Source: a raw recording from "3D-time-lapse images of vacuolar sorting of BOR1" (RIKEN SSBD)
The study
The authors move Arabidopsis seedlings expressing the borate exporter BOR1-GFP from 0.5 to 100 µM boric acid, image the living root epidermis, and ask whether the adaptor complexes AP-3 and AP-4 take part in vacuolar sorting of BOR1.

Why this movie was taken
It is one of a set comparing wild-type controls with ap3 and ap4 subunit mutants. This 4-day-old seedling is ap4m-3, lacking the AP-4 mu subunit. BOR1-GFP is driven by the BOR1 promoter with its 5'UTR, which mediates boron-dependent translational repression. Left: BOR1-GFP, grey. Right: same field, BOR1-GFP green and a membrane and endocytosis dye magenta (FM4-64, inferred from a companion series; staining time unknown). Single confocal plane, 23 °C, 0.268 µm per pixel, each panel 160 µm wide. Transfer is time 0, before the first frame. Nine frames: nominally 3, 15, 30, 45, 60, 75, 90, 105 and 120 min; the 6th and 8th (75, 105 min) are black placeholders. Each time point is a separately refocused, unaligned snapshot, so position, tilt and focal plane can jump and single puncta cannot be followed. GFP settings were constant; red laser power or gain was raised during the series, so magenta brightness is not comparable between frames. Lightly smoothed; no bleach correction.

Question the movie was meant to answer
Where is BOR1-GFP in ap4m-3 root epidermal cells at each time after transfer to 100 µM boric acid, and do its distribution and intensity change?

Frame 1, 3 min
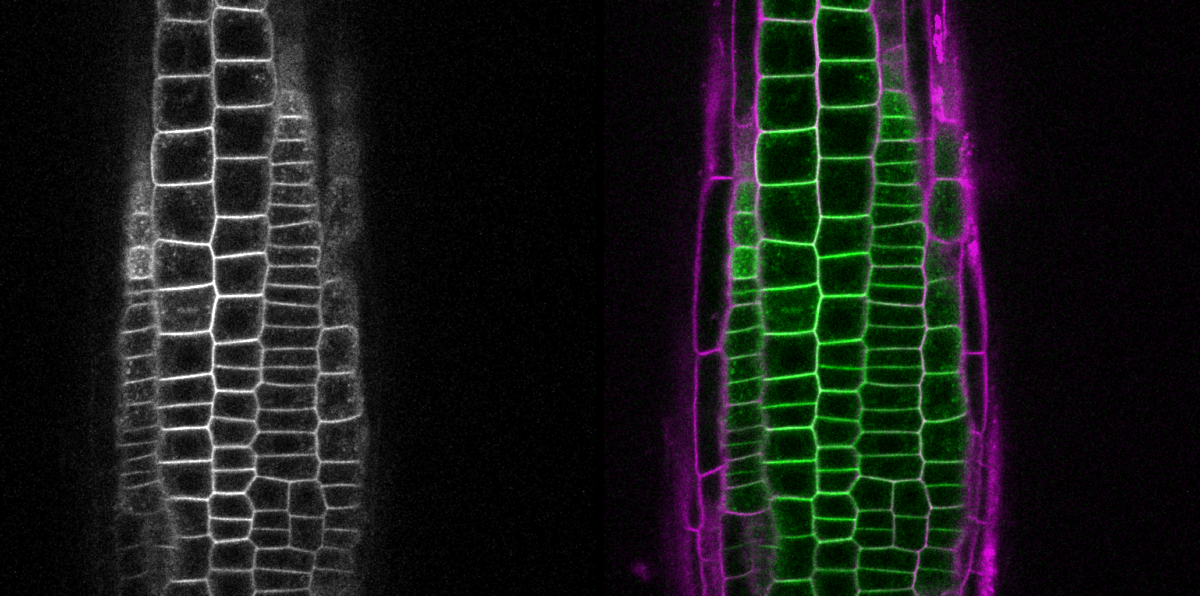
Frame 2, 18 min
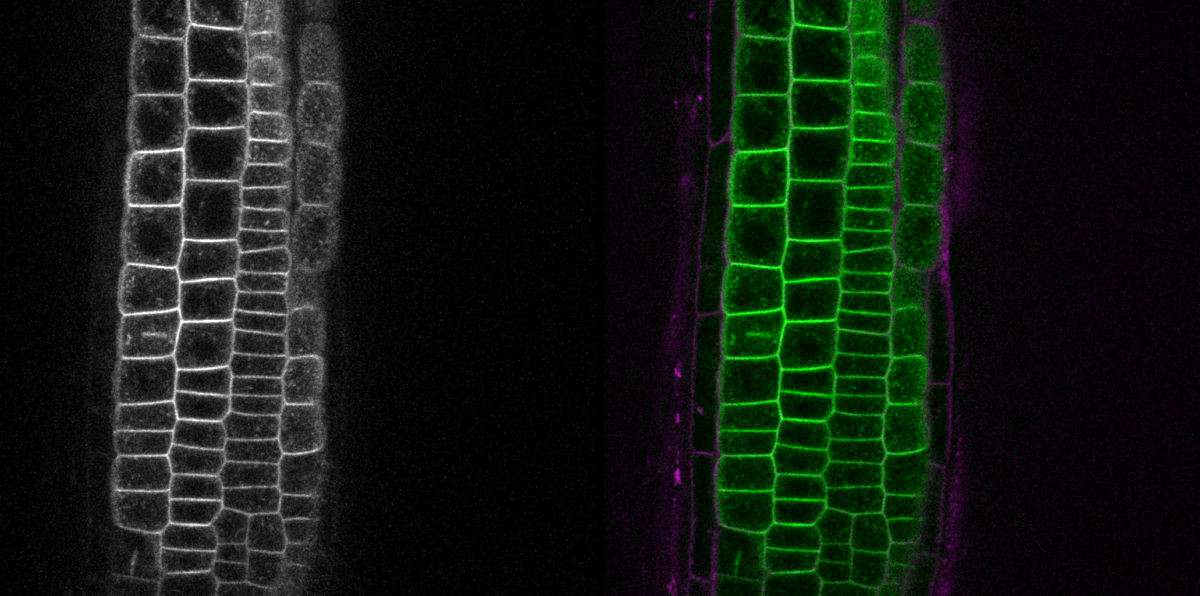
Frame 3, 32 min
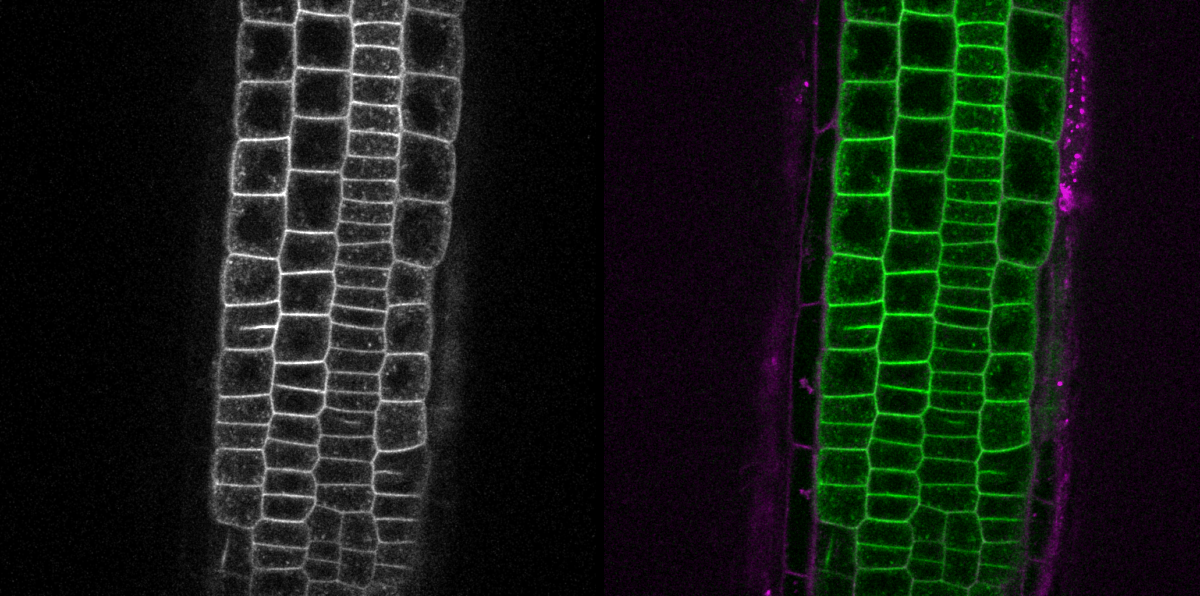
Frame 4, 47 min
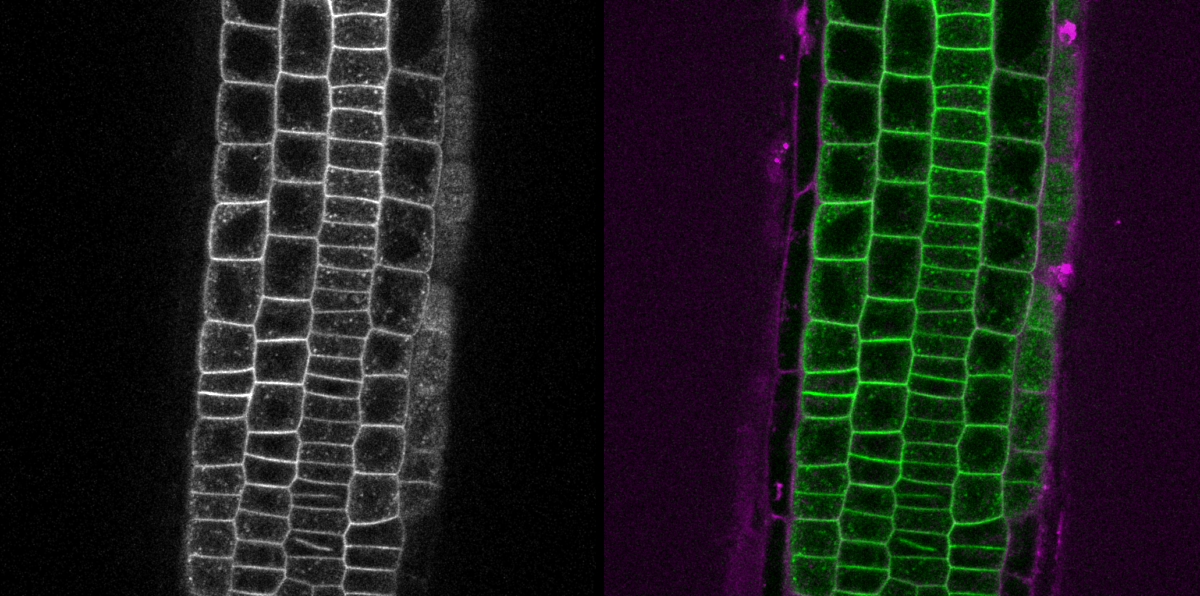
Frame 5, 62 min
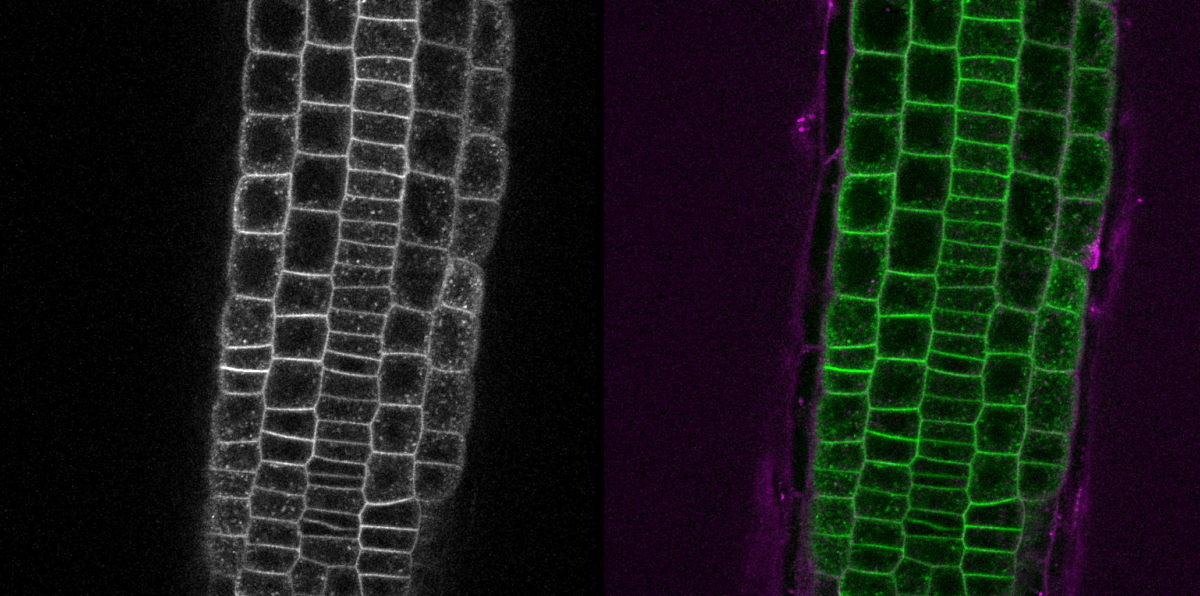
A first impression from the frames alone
BOR1 removal starts late but then proceeds at nearly the wild-type pace: a longer lag rather than a slower rate. Outlines in this root stay near their starting level to 47 min, are about 85% at 62 min, half at 91 min and a third at 120 min. From 62 to 91 min this is a loss of roughly 40%, and from 91 to 120 min about a third. Over the same intervals wild type goes from about 40% to 22% to 14%, so its proportional loss is similar. The mutant curve therefore looks like the wild-type curve shifted by about 40 min, and ap4b-2 by about 20 min. The puncta peak is shifted too (62 min here, about 32 min in wild type), near the start of clear outline loss in each. Inference: loss of AP-4 may delay a trigger or priming step, such as boron sensing, ubiquitination, or positioning of a factor that must itself be delivered to the plasma membrane, rather than slow each round of uptake and sorting. A simple block at the trans-Golgi network with recycling would more naturally lower the rate throughout. Display saturation at 3 min, a new focal plane at 91 min, unequal boron arrival and a single root per allele could all imitate a lag.

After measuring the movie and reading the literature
Without AP-4, BOR1 removal starts about 40 minutes late
In both of two root movies lacking a part of the AP-4 sorting complex, the boron exporter BOR1 reached half its starting level at the cell edge about 40 minutes later than in the two control roots; once loss was under way one mutant matched the normal late pace and the other was slower, and with one root per mutant the cause is untested.

Not testable here: replicate roots, when boron reached each root, bleaching, and BOR1 ubiquitination. There is one root per movie, so cause and mechanism are open.

When boron becomes plentiful, Arabidopsis roots take the exporter BOR1 off the plasma membrane and destroy it. The first reader proposed that without AP-4 this starts late and then runs at nearly normal pace. I followed the same cell walls through five movies.

The late start is seen in 2 of 2 AP-4 mutant roots and in 0 of 3 others. At 47 min, 20 of 26 patches in ap4m-3 and 18 of 30 in ap4b-2 kept at least 80% of their signal, against 3 of 91 in the two wild types and 3 of 33 in ap3m-1. Half was lost at 91 and 89 min, against 40-53 min. Cytoplasmic spots peak late too, at 62 min rather than 32-47. Scaling the wild-type rate alone does not describe this.

The normal pace holds in 1 of 2. In ap4m-3 late rates match wild type (13 of 26 patches below the wild-type median); in ap4b-2 they are lower (27 of 30). Neither mutant reaches wild type's fastest half hour (0.018 and 0.015 per min against 0.024-0.029).

Models disagree. A shift describes ap4m-3 as well as or better than a stretch, and a stretch describes ap4b-2 far better. A BIC over five curves mildly favours a lag. A toy recycling model fitted to one wild type does best with a later trigger and a somewhat slower exit, but fitted to the other wild type it works poorly. I infer a programme that is both late and somewhat slower (about half likely). A pure trigger delay remains possible, and so does late boron arrival, which would give the same curve; two late AP-4 roots and three agreeing others make it less likely.

Could processing have made it? Display saturation and gamma could hide early loss, but unsaturated points show the same delay. These are single, refocused planes, not projections, so plane jumps add noise; ap4b-2 kept a stable field and shows the same delay. Patch medians could blend cells with different onsets, yet most patches individually are late. An unknown black level makes the faintest wild-type values, hence the pace comparison, uncertain.

Nearest opened paper: PMC8136889 follows the same reporter after the same shift and finds that BOR1 lacking its ubiquitination site stays at the membrane for 120 min. New here is the late onset in two AP-4 mutant roots, with lag and rate separated. The source paper could not be found and may already report slower loss.

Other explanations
1. Pure lag, then normal pace (reader's; about 20%). For: ap4m-3 shift of 41-51 min, WT-like late rate, trigger-only toy fit 0.048 against WT-2A. Against: ap4b-2 late rate low in 27 of 30 patches, its shift grows from 26-35 min at t70 to 45-55 at t35, trigger-only fit 0.112.
2. Late boron arrival, gel contact or batch (about 15%). Makes the same curve as a pure lag and cannot be excluded: one root per allele, no tracer; a related paper covers roots with a boron-containing gellan block (PMC8136889). Half-times vary within one WT root from 32 to 67 or 40 to 76 min (10-90%). Against: 2 of 2 AP-4 roots are late, 3 of 3 others agree within about 13 min.
3. Simple exit block at the trans-Golgi network, rate only (about 7%). Against: WT-fitted toy model, rms 0.10-0.18 in all four comparisons, and proportional hazards fail. For: in ap4b-2 against WT-3D it is no worse than most alternatives, and the toy model is only illustrative.
4. Continued synthesis or delivery masking early loss (about 5%). Not testable.
5. Saturation, focus, bleaching or intensity floor as the whole cause (about 3%). Subtracting a 3-6% floor raises WT late rates more than mutant ones, i.e. widens the pace gap; black-level clipping would do the reverse and its size is unknown.

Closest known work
Nearest: PMC8136889 (opened). Same BOR1-GFP, same 0.5 to 100 uM shift, plasma-membrane signal quantified over 120 min; WT is lost rapidly, ubiquitination-defective K590R stays at the membrane. No AP-4 mutant in the passages read, and retention rather than late loss. What is left as new: the late onset in two AP-4 mutant roots, with the lag and the rate measured separately.
PMC7997971 (opened): AP-4 in a vacuolar-trafficking zone of the TGN; no BOR1 kinetics in passages read.
PMC9402974 (opened): review; AP-4 needed for vacuolar sorting of GFP-CT24, and MOT2, NRAMP3/4 missorted to the plasma membrane in ap4m. Sorting defect, no time course in the passages read.
PMC4737877, PMC3954168 (not opened, abstracts only): BOR1 degradation at high boron.

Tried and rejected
- Unregistered ridge median: same trend; replaced because fields move.
- First registration script failed, missing library; rewritten.
- About six ap4m-3 patches collapsed at 18 min because the left cell file left the mapped position or focus (a check overlay); excluded. Result unchanged without any filter: ap4m-3 early/late 0.0060/0.0177, ap4b-2 0.0063/0.0142.
- Dim patches in ap4b-2 brighten (start vs t50 r = -0.86), regression or refocus; dropped.
- First toy model had an unfitted WT curve (late/early 1.35 vs measured 0.7-0.9); replaced by a WT-fitted one.
- My first draft said WT does not accelerate; a check shows it does, earlier. Withdrawn.
- Puncta detector also counts grazing cells at 3 min: timing used, not absolute numbers.
- Magenta not used as a focus or bleaching reference; its settings changed.

